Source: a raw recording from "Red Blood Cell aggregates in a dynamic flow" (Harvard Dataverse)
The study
Human red blood cells in their own plasma flow through a microchannel while a second fluid stream entrains and shears the blood layer. The authors developed automatic detection of cell aggregates in such recordings.

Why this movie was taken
It is one of 30 recordings, one per condition (two samples, three hematocrits, five flow rates). This one is sample #11, 15% hematocrit, 37 °C, 5 µL/hr, listed shear rate 6.5/s. Transmitted light, 20X, about 0.54 µm/pixel (inferred). 60 frames, 0 to 7.4 s, 0.125 s apart (acquired at 160 frames/s, subsampled to 8/s). Single view cropped to the blood layer; entraining fluid above, wall below, flow right to left (all inferred). Only the processed video exists. The tint is not a stain or an identity: it codes detected object size in each frame, from indigo/blue (smallest) through cyan, green, yellow and orange to red (largest) (order inferred, limits unknown). Small black circles appear to mark centroids. Touching or overlapping cells can be tinted as one object, so a colour change need not mean binding or break-up. Motionless specks are probably dirt. Time since flow onset is unknown; no stimulus is recorded.

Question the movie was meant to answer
How are red cells grouped by size at this hematocrit and flow rate, and does that grouping change as they flow?

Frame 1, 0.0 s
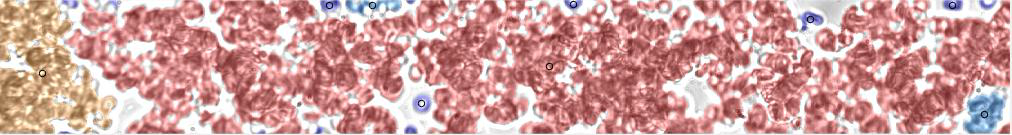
Human red cells are suspended in their own plasma, where fibrinogen and other large proteins draw neighbouring membranes together, by bridging or depletion in the two standard models. The attraction is weak and reversible: in other work, slow flow lets cells stack into rouleaux and branched clumps, while higher shear pulls them apart and leaves deformable single discs. Here the entraining stream drags the blood layer at a listed 6.5/s, low enough that aggregates would be expected to survive in part. The recording tests how cells are grouped under that balance, and whether the grouping changes as they travel.

At this moment most cells belong to one network spanning nearly the whole layer, which the size code ranks as the largest object. A second large group at the downstream end is separated from it by a narrow plasma channel; in the close-up, a pale-centred cell, probably a disc seen face-on, sits at that group's margin. Only a few single cells and small clusters lie free in the plasma gaps or at the layer's edges. The dense, dark patches are probably cells stacked or overlapping in depth, so the network's size shows crowding and contact but cannot prove adhesion. One frame cannot yet show motion or turnover.

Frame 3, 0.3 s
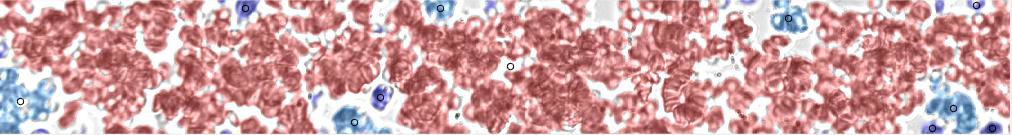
The flow carries the red cells downstream as a crowded, still-connected layer. Matched cells in its upper part advance by about 110–260 µm/s and those nearest the wall by only about 50–60 µm/s, so no more than roughly an eighth of the field has been renewed by 0.3 s. Crowding, rather than wholesale replacement, is what makes most individuals hard to match. One spanning network persists at every sample, but largely the same blood is still in view, so this does not yet show how uniform the stream is.

The second large group at the downstream end loses its label by 0.1 s, too soon to have been swept out whole. Its near-wall cells are still there, counted with the network, and at 0.3 s some of them stand apart again as a smaller cluster, while its upper part is leaving view. A gained and then lost contact explains this without any binding or break-up.

Small free clusters are somewhat more numerous, partly through such relabelling. In the close-up, plasma gaps replace a dense patch as cells pass through. Closely spaced parallel bands beside the gaps resemble discs stacked face to face and seen edge-on. They favour short rouleaux within the network over chance overlap alone, though only persistence under shear would demonstrate adhesion.

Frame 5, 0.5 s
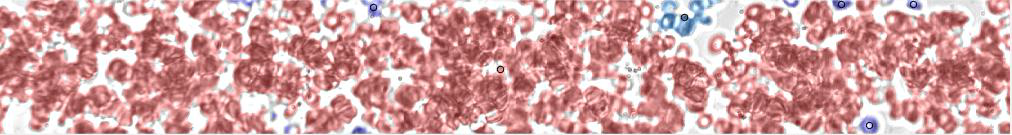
The shear across the blood layer now shows in the cells' motion. A small group of pale-centred cells at the entrained edge moves downstream about three times as far per sample as a probable cluster near the wall, so cells at different heights slide past one another. Height is not the whole story: in the upper layer, cells at similar distances from the wall advance at anything from about 110 to 260 µm/s, so they probably also lie at different depths in the channel. Some apparent contacts are then likely to be cells passing in front of one another.

The edge group stays together over 0.25 s while its cells spread and rearrange. That suits weak, flexible adhesion, though shared flow could also keep neighbours together briefly.

Fewer groups now lie outside the spanning network. The near-wall cluster loses its separate identity by 0.5 s, too far upstream to have left view, so it probably touched or overlapped cells carried over it. Such contact enlarges the network without showing new binding. The separate group at the downstream end may instead have been swept out.

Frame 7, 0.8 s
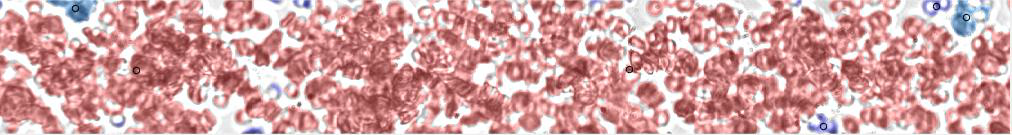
The red cells no longer form one continuous network. From 0.6 s they make up two large tracts, each ranked among the largest objects, separated by plasma. The split need not mean that adhesion failed, because in a layer this crowded a single narrow plasma gap or point of contact decides whether thousands of square micrometres of cells count as one object or two. By 0.8 s the division lies much nearer the downstream end. It has shifted by about two-fifths of the field in one sample, several times farther than even the fastest cells travel, so it cannot be the same gap carried by the flow: cells bridged the first gap while contact was lost at another.

The pale-centred edge group loses its separate label by 0.6 s, probably by touching the network before it could leave view. At 0.8 s the small group at the upstream entrained edge is probably a new arrival, whereas the dark one near the downstream end is too far from the inflow and was probably counted with the network a sample earlier. Dense clumps and striped, rouleau-like stacks remain within both tracts, so local grouping looks similar even as its large-scale connections change.

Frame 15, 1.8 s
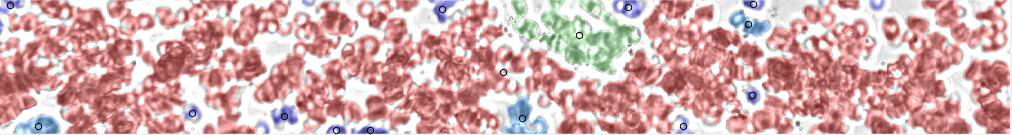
The blood layer keeps losing and regaining its large-scale connection as plasma gaps open, slant with the shear and move downstream. The two tracts at 0.8 s are one network at 0.9 s, two again at 1.0 s and one at 1.1 s. At 1.3 s they are two large tracts with a mid-sized group leaving at the downstream end, at 1.4 s three tracts, and by 1.5 s one network, which persists to 1.8 s. The earlier split was therefore transient. Such rapid switching suits a layer near its connectivity threshold, where a few contacts decide the count, better than mass disaggregation.

A more sustained change is that separately detected small groups rise from about five to ten or more from 1.1 s, mostly along the entrained edge and later also near the wall. The layer also has fewer broad dense clumps by 1.8 s, so a sparser stretch of blood is probably passing, although shear may detach some cells. The mid-sized group at the entrained edge at 1.8 s is too new to call a stable aggregate.

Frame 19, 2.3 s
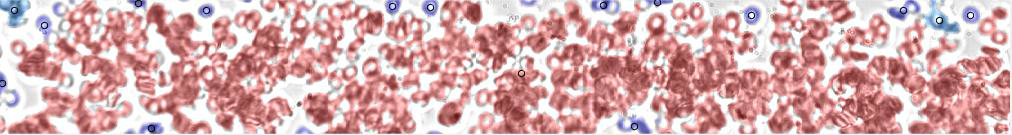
The cells still divide and rejoin by contact, while local clumping appears unchanged. The mid-sized group at the entrained edge loses its separate identity by 1.9 s, too far upstream to have left view, so it probably touched the network, as doubted earlier. The blood layer forms two large tracts at 1.9–2.0 s and one network from 2.1 s. The dividing gap shifts from mid-field to near the downstream end within one sample, much farther than nearby cells travel. Contacts therefore probably bridged one gap while another opened.

A near-wall cluster, probably the same one at 2.0 and 2.1 s, drifts slowly and rearranges before joining the network by 2.3 s. Small groups fluctuate between about eight and fifteen without a trend, giving no sign of progressive disaggregation. Broad dense clumps are prominent again upstream by 2.3 s, so the sparser stretch was at most brief. New striped stacks at the downstream end suggest rouleaux, though their cells cannot be followed long enough to prove adhesion.

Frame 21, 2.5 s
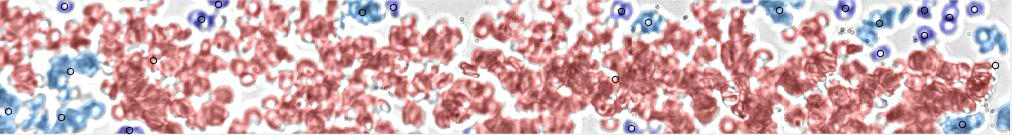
Shear now separates one group visibly enough to follow its outline. By 2.4 s a mid-sized group at the downstream end stands apart from two large tracts. By 2.5 s its near-wall cells have barely advanced, while cells higher in the group have moved perhaps two to three times farther. The group is now detected as at least three smaller clusters, and some upper cells appear to have joined the neighbouring tract. Unequal speeds across the group probably opened plasma between its parts, whether by pulling apart adhering cells or simply separating cells that had only touched.

Separately detected small groups reach about twenty, above the earlier range. Many lie at the upstream entrained edge, where plasma is wider, so incoming sparser blood explains much of the rise. In mid-layer, a plasma gap slants with the shear, its entrained side farther downstream, beside edge-on cells. Dense clumps persist in both tracts, so this is local separation rather than general disaggregation.

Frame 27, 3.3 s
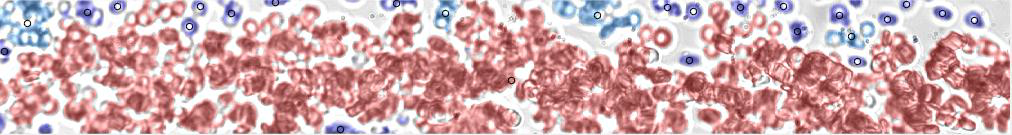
The red cells' most persistent visible grouping so far is at the entrained edge, where a small dark cluster can be followed from 2.5 to 3.3 s. It stays compact as it travels downstream at a nearly steady speed of about 130 µm/s, and a trailing single cell appears to touch it by 3.3 s. Holding together this long under shear favours adhesion, but cannot prove it: two nearby single cells also travel side by side from 2.9 s without joining, so shared flow alone can keep neighbours close.

Below them, a plasma pocket at the wall drifts more slowly and shrinks as cells pass over it. The two tracts merge by 2.8 s, and one network persists, with mid-sized groups separating only briefly, at its ends and once along the entrained edge at 2.8 s. Upstream, banded cylinders with smooth common outlines, clearest at 3.0 s, strengthen the case for rouleaux. Roughly fifteen to twenty-seven small groups, many of them single cells, occupy a plasma-rich margin advancing downstream, which points to arriving sparser blood rather than progressive break-up.

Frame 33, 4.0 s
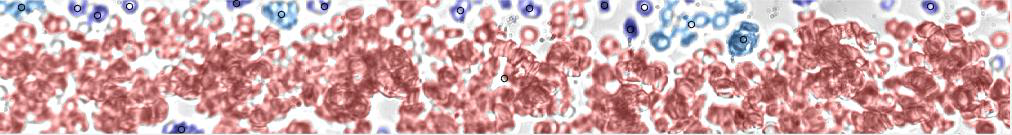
Rouleau-like stacks now appear to survive shear for long enough to be followed. A curved, banded stack at the upstream end at 3.3 s can probably be traced to mid-field by 4.0 s. It stands nearly upright at 3.4–3.5 s, then leans with its entrained-side end ahead by 3.9 s. Bending and tilting without obvious loss of face-to-face banding strengthens the case for adhesion, although crowding obscures the stack's ends.

A second, shorter stack enters upstream along the entrained edge at about 3.6 s. It belongs to the network through 3.9 s and is counted separately at 4.0 s, yet it stays compact, so only a contact or an overlap with the network need have been lost.

Both stacks travel at roughly 300 µm/s, while single face-on discs along the same edge make only about 120–140 µm/s and near-wall cells about 65 µm/s. Stacks therefore overtake discs at the same distance from the wall, which places them at a faster depth in the channel, and some of their joins with loose cells are probably overlaps in projection. One main network persists. Small groups fall from about twenty-four to roughly fifteen, as expected if the count follows passing plasma-rich margins, with no sign of progressive disaggregation.

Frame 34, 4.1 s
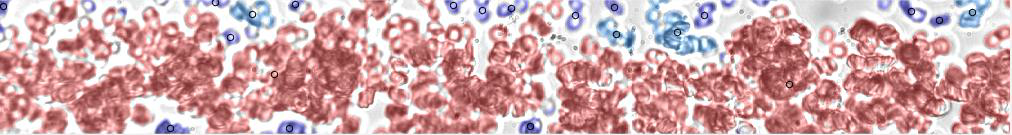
The dense cells at the upstream entrained edge travel largely as a unit, even as the wider network divides. A thick clump capped by an arch of cells around a plasma pocket at 4.0 s moves downstream and is recognisable at 4.1 s, with the arch still joined to the clump. A bent rouleau would explain that arch, though overlap in depth could too. Plasma, two face-on discs and a short, tilted banded stack now follow behind it.

The network is counted as two tracts, separated near mid-field by a plasma gap that probably widened from a narrower one at 4.0 s; one lost contact would be enough. At the entrained edge, the short stack followed earlier catches up with slower loose cells and is now grouped with them, while others of those cells form a separate cluster. It may have touched them or may only be passing at another depth, so the new grouping says little about binding, but the stack itself stays compact. A near-wall cluster advances only about a fifth as far as the clump, and single discs at the entrained edge only about half as far, so shear continues without general break-up.

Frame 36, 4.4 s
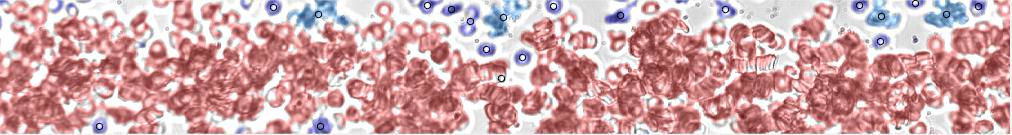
The two tracts reconnect by 4.3 s and form one network through 4.4 s, while two short, banded stacks hold together inside it. The clearer stack, upstream in mid-layer below the dark arch of cells, keeps its length, straight outline and near-flow-parallel orientation from 4.1 to 4.4 s. A second, near mid-field, remains recognisable as it advances at a similar rate. A near-wall cell or small group moves only about a third as far before losing its separate label, probably by contact with cells passing over it. Stacks aligned with the flow span little of the velocity gradient, so their survival favours adhesion without showing how strong it is.

At the entrained edge, the short stack followed earlier probably persists as two compact parts; a plasma gap widens between them by 4.4 s, even as both are counted with the network. Contact labels and local cohesion therefore diverge. Small groups stay near twenty, giving no sign of net disaggregation.

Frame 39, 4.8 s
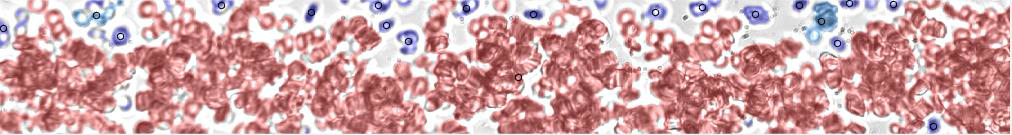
The layer's large-scale connections break and re-form within 0.4 s, while compact stacks pass through the changes intact. The network divides into two tracts at 4.5 s and four at 4.6 s, then is counted as one again by 4.8 s. Such rapid reversal again suits a few changing contacts better than mass break-up and re-adhesion; the downstream tract at 4.6 s also ranks smaller partly because it leaves view.

At the entrained edge, the leading part of the divided stack is counted apart from the network with loose cells at 4.5 s, then back within it by 4.6 s. It stays compact while the trailing part falls slightly farther behind.

In mid-layer, the dark arch folds into a rounded clump as it travels, as a flexible rouleau might, though rotation could look similar. The banded stack beneath it can be followed to 4.6 s, then becomes hard to match. A near-wall cell moves at roughly two-fifths of the arch's speed. The layer as a whole is beginning to slow: cells along the entrained edge now make about 90 µm/s, against about 120 µm/s at 4.0 s, and small groups remain near twenty.

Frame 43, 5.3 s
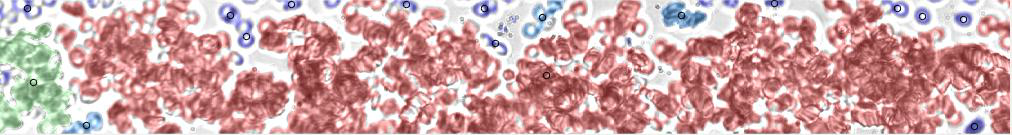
The whole layer slows while its cells keep their grouping. Between 4.0 and 5.3 s the near-wall cells drop from about 65 to 40 µm/s and cells along the entrained edge from about 120 to 80 µm/s. A fall at both heights points to weaker driving flow rather than to a change in the cells, though the movie does not report the pump.

A compact cluster at the entrained edge keeps its cohesion while its link to the crowded layer comes and goes. It is counted apart at 4.8 s, probably touches the network at 4.9 s, and is free again from 5.0 to 5.3 s. It advances at about 160 µm/s, easing slightly and overtaking the discs beside it, so some of these links may be overlap at different depths; it also appears to turn its long side into the flow. Just downstream, a looser chain of cells is counted as one group, then two, then one again, as expected where single contacts decide the label. The contrast favours stronger local adhesion in the compact cluster.

One network spans the layer through 5.1 s. By 5.3 s a plasma channel sets off a mid-sized group at the downstream end, which ranks smaller partly because it is leaving view. Near-wall cells move about a quarter as far as the edge cluster, and a broad dense clump upstream stays recognisable. Small groups ease from near twenty to about fifteen, without general disaggregation.

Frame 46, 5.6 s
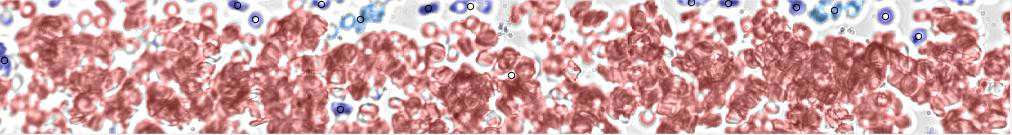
The blood layer remains one large network while shear opens and closes contacts along its entrained side. The downstream group ranks smaller at 5.4 s as it leaves view, so its shrinkage says nothing about break-up. The compact edge cluster loses its separate label at 5.4 s, probably by touching the network. At 5.5 s a mid-sized branched group stands apart there, with a short banded stack at its wallward end, and by 5.6 s it is counted with the network again. One or two contacts could account for this.

In mid-layer, a dense clump with a tapered downstream end can probably be followed from 5.4 to 5.6 s. Clear banding and a smooth outline at 5.5 s suggest a rouleau exposed in plasma; by 5.6 s it appears to touch cells ahead. A near-wall cell or cluster moves roughly a fifth as far as mid-layer cells. Small groups stay near twelve to fifteen, so contacts change without net disaggregation.

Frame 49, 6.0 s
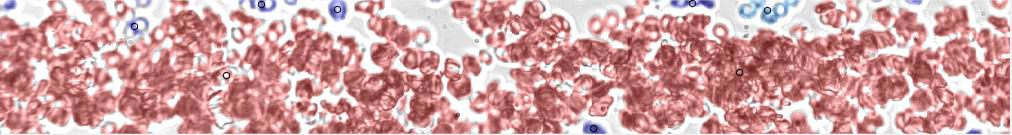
The layer divides again as shear tilts and draws out a plasma gap, while a short stack beside it holds together. The cells are one network through 5.9 s and two tracts at 6.0 s. The gap at the entrained edge moves downstream and opens obliquely toward the wall, with its entrained side ahead. At its margin, a small banded stack, probably the one at the wallward end of the branched group at 5.5 s, can be followed at a nearly steady speed of about 170 µm/s. It lies against neighbours on both sides at 5.9 s; by 6.0 s plasma has opened behind it and it remains with the downstream tract. Losing that contact may have been enough to divide the network.

A near-wall cell advances only about a sixth as far as this stack, so the velocity gradient is still steep below it. Above it the gradient does not continue: cells along the entrained edge advance only about half as far as the stack, which again suits a slower depth. Separate small groups fall from about fourteen to six, mostly because edge cells touch neighbours or leave view. The broad upstream clump persists, so neither net aggregation nor break-up is evident.

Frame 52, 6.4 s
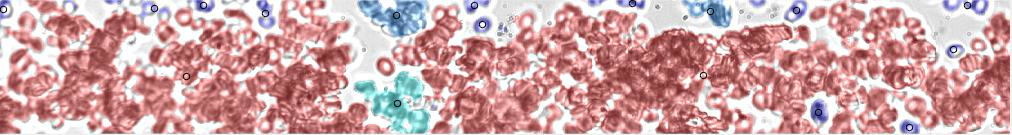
The same plasma gap is bridged and then lost again as shear carries it downstream, leaving two islands of cells inside it. The two tracts become one network at 6.1 and 6.3 s, then divide by 6.4 s. This time a mid-sized group at the entrained edge and another near the wall stand apart just upstream of the gap; both were counted with the network one sample earlier, so losing a few contacts may explain them.

Stacks hold together better. A banded rod on the upstream shoulder of the dense clump can probably be followed from 6.1 s, straightening almost parallel to the flow, with a smooth outline that favours a rouleau. Nearby, a short edge stack leaves the network's count and joins a loose cluster by 6.3 s without dispersing, exchanging contacts while keeping its form. A near-wall cell moves roughly a sixth as far as these stacks. Separate groups rise from six to about fifteen, reversing the recent fall, so neither change was a trend.

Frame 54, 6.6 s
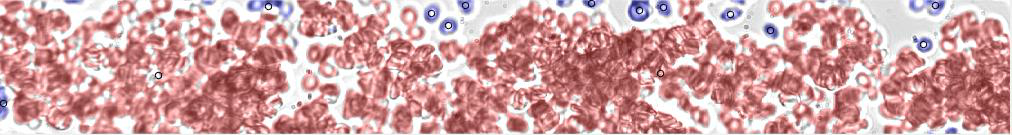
The large-scale connection switches twice more, now at two plasma gaps, while the cells beside them stay clumped. By 6.5 s cells bridge the downstream gap and both islands rejoin the network; the edge island stays compact and advances steadily, so only its contacts changed. At the same time, plasma further upstream sets off a large group, smaller in rank partly because it is still entering view. By 6.6 s that group is counted with the main tract again, while the downstream gap divides the layer in two. The close-up shows the dense rear of the downstream tract moving away, leaving plasma and face-on discs behind: passage, not break-up.

At the entrained edge, the loose cluster separates into smaller groups around a compact core, suggesting that its outer contacts were weak. The rod beside the dense clump keeps pace with it, but its outline is less distinct by 6.6 s; bending, rotation or loosening could explain this. Separate small groups number about a dozen, without net disaggregation.

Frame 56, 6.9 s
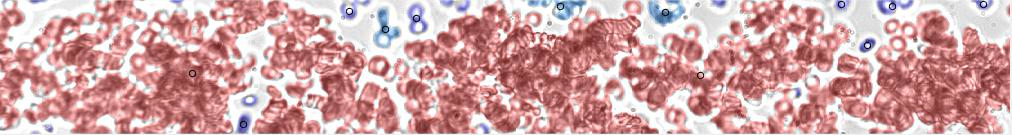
The layer stays divided in two throughout, but the dividing line probably shifts upstream at 6.9 s. Cells just behind the wide gap seem to gain contact with the downstream tract and lose it with the upstream one, so they change group without dispersing. Within the gap, a face-on disc and a narrow, probably tilted cell now lie alone near the wall; faster cells passing over them may have uncovered them.

The rod beside the dense clump survives: its closely spaced bands are distinct again by 6.8 s, and it stays attached as its upstream end angles toward the entrained fluid. Bending or rotation therefore explains its earlier blurring better than loosening does. Near-wall cells advance about a quarter as far.

At the entrained edge, two discs come into contact by 6.8 s and turn upright together, while several clusters leave the network's count intact. Ten small groups, against twelve at 6.6 s, show no net disaggregation.

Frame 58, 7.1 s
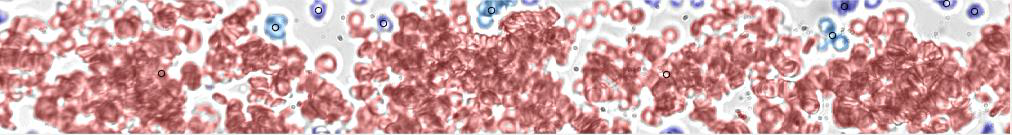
The layer's largest connections split and recover within a quarter of a second: two tracts at 6.9 s, four plus a mid-sized near-wall group at 7.0 s, then two again at 7.1 s. A single face-on disc at the edge of the wide gap shows how little this takes. It travels steadily, yet is counted with the network, then alone, then with it again.

Near the wall, a clump advances on the slow, narrow cell left in the gap and appears to touch it by 7.0 s, so shear creates contacts as well as opening plasma. That combined group then rejoins the downstream tract's count.

The rod on the dense clump keeps its close banding and moves several times faster than the near-wall cell while turning back toward the flow direction, further support for a cohesive rouleau. Behind the clump, plasma moves into the close-up as cells pass. Small groups end at eight, without evidence of general break-up.

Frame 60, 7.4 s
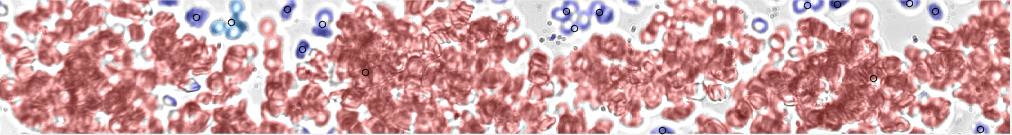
The network joins and divides once more while its rouleau-like stacks persist. Cells bridge the wide downstream gap by 7.3 s, making one network, but by 7.4 s a slanted plasma gap farther upstream splits it into two tracts. In the close-up, the dense clump moves into former plasma, so this darkening is passage rather than growth. Its rod keeps visible banding and tilts again, although its ends are less distinct.

Several face-on discs at the entrained edge advance only about half as far as the rod, at similar distances from the wall: roughly 75 against 170 µm/s. They probably lie at a slower depth in the channel, as the edge discs overtaken by stacks at 3.6–4.0 s did. Near-wall cells move about an eighth to a fifth as far as the rod. Loose edge discs leave the network's count and separate, raising small groups from eight to about fourteen, within the earlier range.

Across 7.4 s, grouping fluctuates through contacts and passing plasma, without a sustained trend toward aggregation or break-up, even though the layer's flow slowed by roughly 40% between 4.0 and 5.3 s.

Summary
Human red cells in plasma attract one another weakly through plasma proteins, while the entraining stream shears them. Over 7.4 s this layer stays near its connectivity threshold, where a few contacts decide whether it is one network or several. One network spans most of it until 0.5 s; it divides at 0.6–0.8 s, rejoins at 0.9 s, divides again at 1.0 s, and repeats this throughout, reaching four large tracts at 4.6 s, one at 4.8 s, four at 7.0 s and one at 7.3 s, before ending as two. The dividing gap can jump much farther in one sample than any cell travels (0.6–0.8, 1.9–2.0 s), so contacts bridge one gap while another opens.

Near-wall cells lag well behind those above. Shear tilts plasma gaps, uncovers cells and carries clumps onto slower neighbours; it visibly separates one group at 2.4–2.5 s. Banded stacks, probably rouleaux, tilt and bend but persist, as at 3.3–4.0, 4.1–4.4 and 6.1–7.4 s. They overtake single discs at the same distance from the wall, so the view superimposes cells from different depths. Between 4.0 and 5.3 s the layer slows by roughly 40%: near-wall cells from about 65 to 40 µm/s and edge cells from about 120 to 80 µm/s. Separate small groups rise from about five to as many as 27 by 3.3 s, fall to six at 6.0 s and end near 14, largely following plasma-rich margins and changing contacts.

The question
The movie answers partly. Most cells belong to one or a few very large connected tracts, with single cells and small clusters mainly at the entrained edge and a few near the wall (0.0, 2.3, 4.4, 6.0, 7.4 s). Grouping changes within one or two samples (4.5–4.8, 6.9–7.3 s), without a sustained trend toward aggregation or break-up. Small groups are fewer after the flow slows, but they were equally few in the first second, so passing blood cannot be separated from an effect of lower shear.

The movie cannot give the true aggregate size distribution. Touching and overlap count as connection, groups cross the field's ends, and size limits are unknown. Work in a similar two-fluid channel, 60 µm deep and viewed with a 4 µm depth of field, also found aggregates overlapping in different planes, and no clear trend at 15% hematocrit and body temperature because separate aggregates were hard to distinguish (PMC6053157). The persistent stacks favour adhesion but do not measure it, and one flow condition cannot show how shear or hematocrit matters.

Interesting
1. One rod on a dense clump tilts while keeping its banding (6.1–7.4 s). Rouleaux may survive this shear by turning and bending rather than breaking. Confidence is moderate, since crowding hides its ends. Compare plasma with protein-free buffer, and step the shear up until stacks separate.

2. Single discs at the entrained edge advance only about half as far as stacks at similar distances from the wall, or less, both at 3.6–4.0 s and at 7.4 s. They probably occupy a slower depth, perhaps after settling, so the projected layer merges cells from different flow planes and some of its contacts are overlaps. The speed difference is secure; its cause is not. Focus scanning with depth-resolved velocimetry would test it.

3. A clump appears to advance onto a slow near-wall cell by 7.0 s. Shear may promote aggregation by creating collisions as well as opposing it. Confidence is low, because passing at another depth looks similar. Three-dimensional high-speed tracking could measure how often contacts last, with and without plasma proteins.

